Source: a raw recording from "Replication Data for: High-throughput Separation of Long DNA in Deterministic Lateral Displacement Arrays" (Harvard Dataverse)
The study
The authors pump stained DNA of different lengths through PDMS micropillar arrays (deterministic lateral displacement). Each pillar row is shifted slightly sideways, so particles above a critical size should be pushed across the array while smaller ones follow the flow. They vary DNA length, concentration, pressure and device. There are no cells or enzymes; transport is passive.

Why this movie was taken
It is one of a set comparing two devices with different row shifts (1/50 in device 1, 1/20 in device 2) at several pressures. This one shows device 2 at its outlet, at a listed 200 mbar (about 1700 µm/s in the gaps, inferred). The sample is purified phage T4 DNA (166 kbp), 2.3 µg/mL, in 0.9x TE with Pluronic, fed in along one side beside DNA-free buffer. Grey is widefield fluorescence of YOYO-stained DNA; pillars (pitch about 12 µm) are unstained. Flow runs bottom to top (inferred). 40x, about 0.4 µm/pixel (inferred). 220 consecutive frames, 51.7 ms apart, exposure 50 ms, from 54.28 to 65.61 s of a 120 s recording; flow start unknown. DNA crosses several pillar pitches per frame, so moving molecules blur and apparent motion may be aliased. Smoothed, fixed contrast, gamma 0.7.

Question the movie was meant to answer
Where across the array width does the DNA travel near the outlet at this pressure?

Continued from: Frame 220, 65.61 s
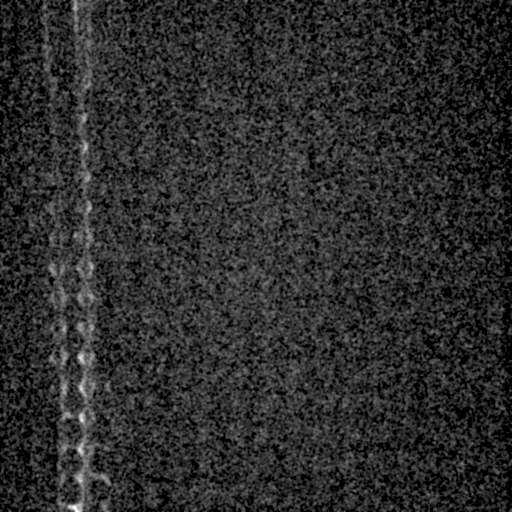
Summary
This passive sorter carries YOYO-stained T4 DNA past offset pillars in pressure-driven flow. Exclusion from the pillar surface should push large coils sideways, while smaller ones zigzag with the flow. The DNA arrived in bursts and stayed within about four gaps beside one edge. Load alternated between two main lanes: three lanes were busy at 56.50 s, most of the visible array was empty at 56.82 s, and a compact inner packet accompanied a draining outer lane at 62.61 s. DNA in the lanes moved about eight posts per frame, near 1.9 mm/s, close to the listed flow speed.

The visible array has two parts. The most upstream rows each step sideways by roughly one part in twenty, away from the DNA's edge. The last eleven rows have no common step; their columns fan out to a comb of solid outlet bars, which gives the lanes their edgeward lean and fixes the exit paths. DNA entered the spaces between successive posts almost only in the stepped rows. There the third gap's share of detectable DNA fell from about a fifth to a twentieth while the inner lane gained, a small edgeward shift near the limit of measurement.

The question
The movie clearly locates the DNA. Both side walls and all of about 17 gaps are in view, and the DNA runs mainly in the second and third gaps from one wall, with weak lanes in the first and fourth. None was detected elsewhere. The frames at 54.28, 62.61, 64.99 and 65.61 s agree, despite changing load.

It also speaks against sustained bumping. Large particles are displaced along the post tilt while small ones follow their streamlines (PMC7770818), and here the tilt points away from the DNA. Companion recordings of this device fit: at 1.7 mbar most DNA leaves in the middle and far half of the width, at 10 mbar mainly in gaps three to seven, at 100 mbar in gaps three and four. Displacement from this edge therefore shrinks with pressure. Probably high shear makes the soft coil behave as a smaller particle, as reported for deformable red cells (PMC7770818). The feed side is out of view, and a changed split between sample and buffer could also move the stream.

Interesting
First, delivery is bursty, from near-empty at 62.82 s to a full inner lane at 64.11 s. Trains could reflect loosely entangled molecules, upstream hold-up and release, or chance arrivals. Diluting the DNA, calibrating brightness against single molecules and imaging the inlet would help.

Second, DNA lingers in the stepped rows. From 64.42 to 64.52 s a ring appeared on three successive posts, one per frame, far slower than the lanes. I am moderately confident of slowing, less of hooking. Edgeward transfers, clearest at 65.35–65.45 s, look like zigzag steps; inward ones fit less well. Millisecond exposures, sparse molecules and rigid tracer beads would separate these.

Third, DNA often bridges two exit paths in a U around the blunt end of an outlet bar, as at 62.61 and 64.99 s. Coils may slow, stretch or drape there, or separate molecules may diverge. The pattern is clear, draping speculative. Fast imaging and dye streamlines at the outlet would test it.

